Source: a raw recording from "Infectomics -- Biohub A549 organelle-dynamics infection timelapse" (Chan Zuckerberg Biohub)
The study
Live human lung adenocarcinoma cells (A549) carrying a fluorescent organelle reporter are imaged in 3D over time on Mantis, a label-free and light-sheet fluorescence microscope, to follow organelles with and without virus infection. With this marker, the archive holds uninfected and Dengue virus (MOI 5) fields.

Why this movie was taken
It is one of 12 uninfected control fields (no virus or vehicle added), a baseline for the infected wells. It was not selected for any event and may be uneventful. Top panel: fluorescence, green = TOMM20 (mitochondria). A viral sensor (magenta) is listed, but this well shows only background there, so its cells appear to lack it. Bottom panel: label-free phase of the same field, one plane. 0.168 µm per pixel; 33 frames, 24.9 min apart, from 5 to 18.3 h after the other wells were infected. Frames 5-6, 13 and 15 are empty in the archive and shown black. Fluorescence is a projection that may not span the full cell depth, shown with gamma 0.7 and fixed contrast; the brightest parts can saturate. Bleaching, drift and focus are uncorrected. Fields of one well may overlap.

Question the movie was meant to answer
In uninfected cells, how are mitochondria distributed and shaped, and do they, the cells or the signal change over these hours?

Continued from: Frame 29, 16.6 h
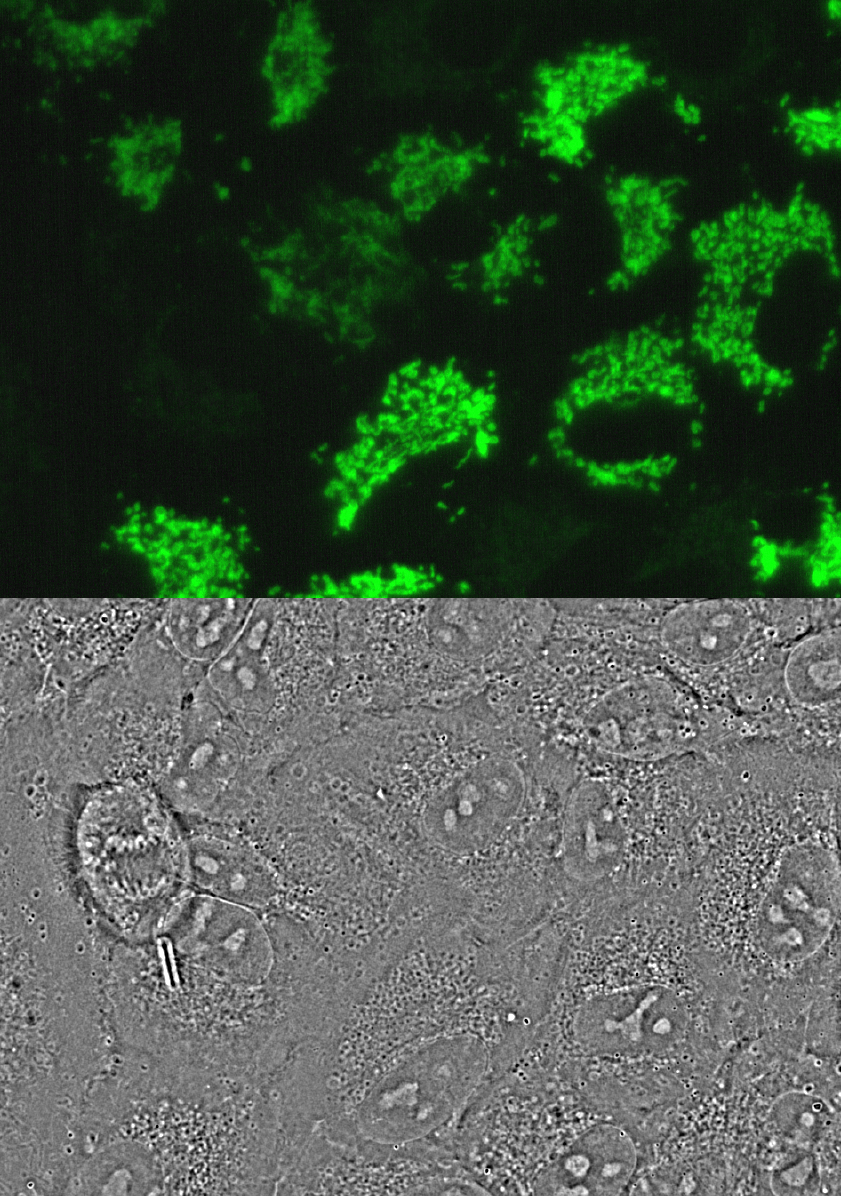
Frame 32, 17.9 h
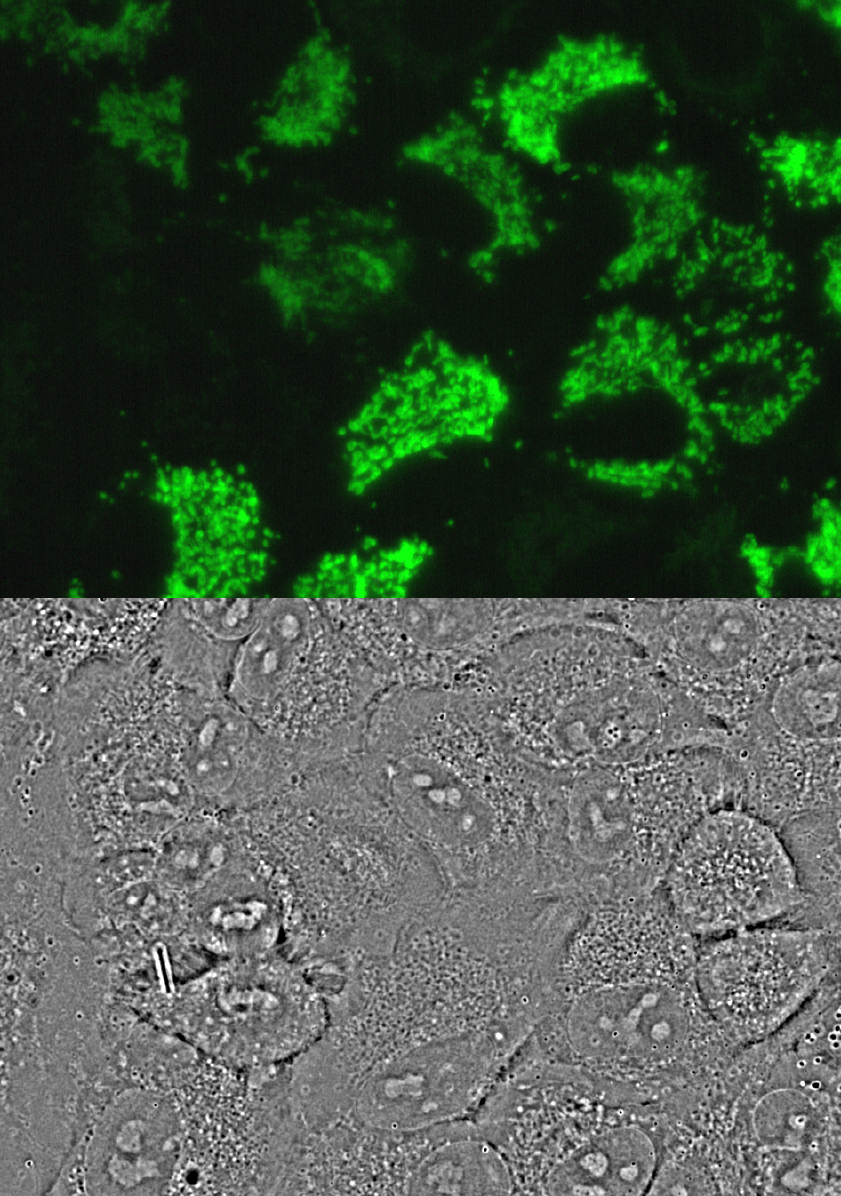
Two more cells divide almost together, and one carries enough TOMM20 to show how mitochondria are shared out. In the right-hand cell, mitochondria still wrap the nucleus at 17.1 h, although its nucleoli have faded. By 17.5 h it has rounded up around a band of chromosomes resembling a metaphase plate, and its mitochondria are separate short pieces around a cleared centre, probably excluded by chromosomes and spindle. By 17.9 h a cleft separates two daughters, each with many scattered pieces, so fragmentation precedes cytokinesis and both inherit a substantial share. This fits the DRP1-driven fission suggested earlier and captures the stage missed in the first division.

The nearly unlabelled third division completes by 17.1 h, and its daughters then flatten and re-form nuclei. Their neighbour loses its nucleoli and has two separated chromosome masses by 17.9 h.

Interphase cells keep their clustered networks: the central cell's island joins its main mass into one crescent, while the lower cell's ring opens on one side.

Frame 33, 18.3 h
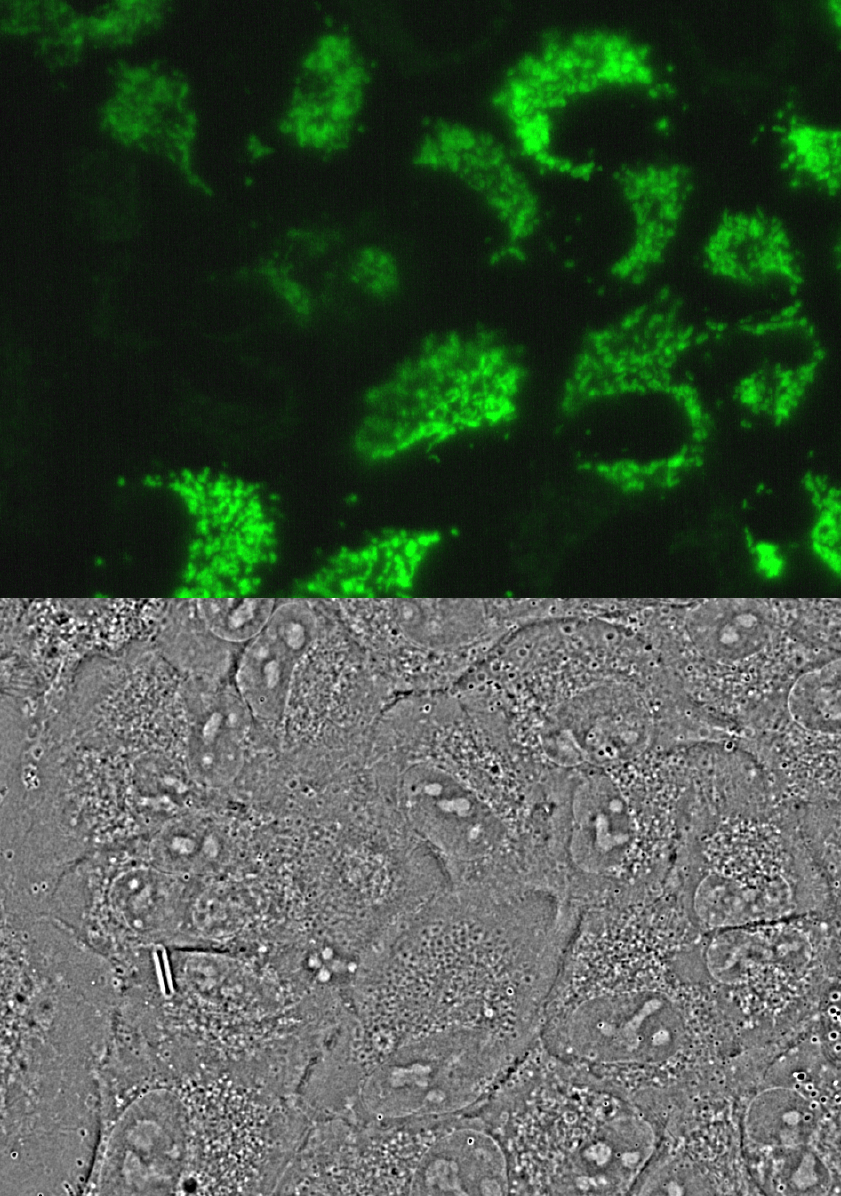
The right-hand cell's daughters leave mitosis and rebuild perinuclear mitochondrial clusters within one 25-minute interval, tightening the 50-minute limit from the first division. Both have flattened, with nuclei and nucleoli re-formed next to their shared border. The pieces scattered through each daughter at 17.9 h are now mostly a compact mass on the nuclear side away from the sister, so the pair is roughly mirror-symmetric. Dynein transport toward the centrosomes, left at the former spindle poles, would probably produce this. Thin rows of rods also line the shared border; some look elongated, so fusion may be resuming, but crowding hides most organelle lengths.

The nearly unlabelled neighbour also completes division, leaving two nuclei across a sharp new boundary. The weakly labelled cell beside it loses about half its visible TOMM20 in this one interval, and the rest splits into two patches although its granular cytoplasm remains. The abrupt loss suggests mitochondria displaced out of the imaged depth by the changing neighbours, but the movie does not show the cause.

Other interphase cells change little: the bright cell where the gap closed extends an arm beneath its nucleus, and the lower cell's ring stays open. Across this recording, mitochondria repeatedly reposition, but obvious cell-wide dispersal into fragments accompanies mitosis and reverses quickly.

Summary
Uninfected A549 cells keep most mitochondria clustered beside the nucleus, probably through dynein transport toward the centrosome, while constantly rearranging them. From 5.0 h, TOMM20 marks caps, crescents and arcs; arcs can disappear within about 25 minutes as nuclei turn and cells crawl. Mitosis briefly overrides this layout. The first labelled division (9.2–10.4 h) scattered mitochondria into pieces and restored arcs within about 50 minutes. The second (17.1–18.3 h) showed pieces around a chromosome plate at 17.5 h, inheritance by both daughters at 17.9 h and clustering again at 18.3 h. DRP1-driven fission, which CDK1/cyclin B1 activates in other dividing cells [PMC3542011], probably produces the pieces. Three nearly unlabelled cells also divided, between 12.1 and 18.3 h. Crawling and post-mitotic spreading closed the gap within view by 16.2 h. No cell visibly died.

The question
The movie answers this partly. Distribution is clear: mitochondria remain perinuclear at 5.0, 8.7, 13.3, 16.6 and 18.3 h, but individual caps and rings change continually. In shape, interphase cells hold threads and short rods without abrupt fragmentation, but probably drift toward shorter organelles. Excluding dividing cells, mean connected length falls from about 4.9 µm (5.0–9.2 h) to 3.9 µm (14.6–18.3 h), and equally sharp frames give 5.5 µm at 8.3 h and 3.7 µm at 16.6 h. Two other fields of this well, which may overlap it, fall similarly; an uninfected field from another well does not. The change is not steady (5.1 µm at 17.1 h), touching organelles inflate length, and the measure did not clearly separate mitotic fragments, so it remains tentative. Cell-wide scattering accompanies mitosis (9.6, 17.5–17.9 h) and reverses. The sheet closes its gap and cells divide. Relative reporter differences largely persist, with no general loss of TOMM20 signal, but saturation and focus prevent conclusions about TOMM20 amount. Function was not measured.

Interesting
1. One weakly labelled central cell loses TOMM20 signal to about 70% of its starting level by 11.7 h, 55% by 17.9 h and 30% at 18.3 h, while the lower interphase cell shows no comparable loss. A nucleus with two nucleoli stays against its concave side, and mitochondrial arms partly wrap that nucleus around 7.9–8.3 h, so it is probably nucleated. Slow reporter loss followed by displacement out of the imaged depth could explain it. Confidence is high for the drop, low for the cause. Full z-stacks with a second mitochondrial dye would test it.

2. The last labelled daughters rebuild mitochondria as near mirror images by 18.3 h, suggesting that spindle-pole position sets early interphase layout. Confidence is high for the pattern in this pair, low for the mechanism. Centrosome labelling and acute dynein inhibition after anaphase would test it.

3. Three of five divisions cluster around or after gap closure (15.8–18.3 h), so contact does not promptly stop cycling here. These cells were probably already committed. Confidence in any link is low; a cell-cycle reporter across many fields, with and without gaps, would test it.

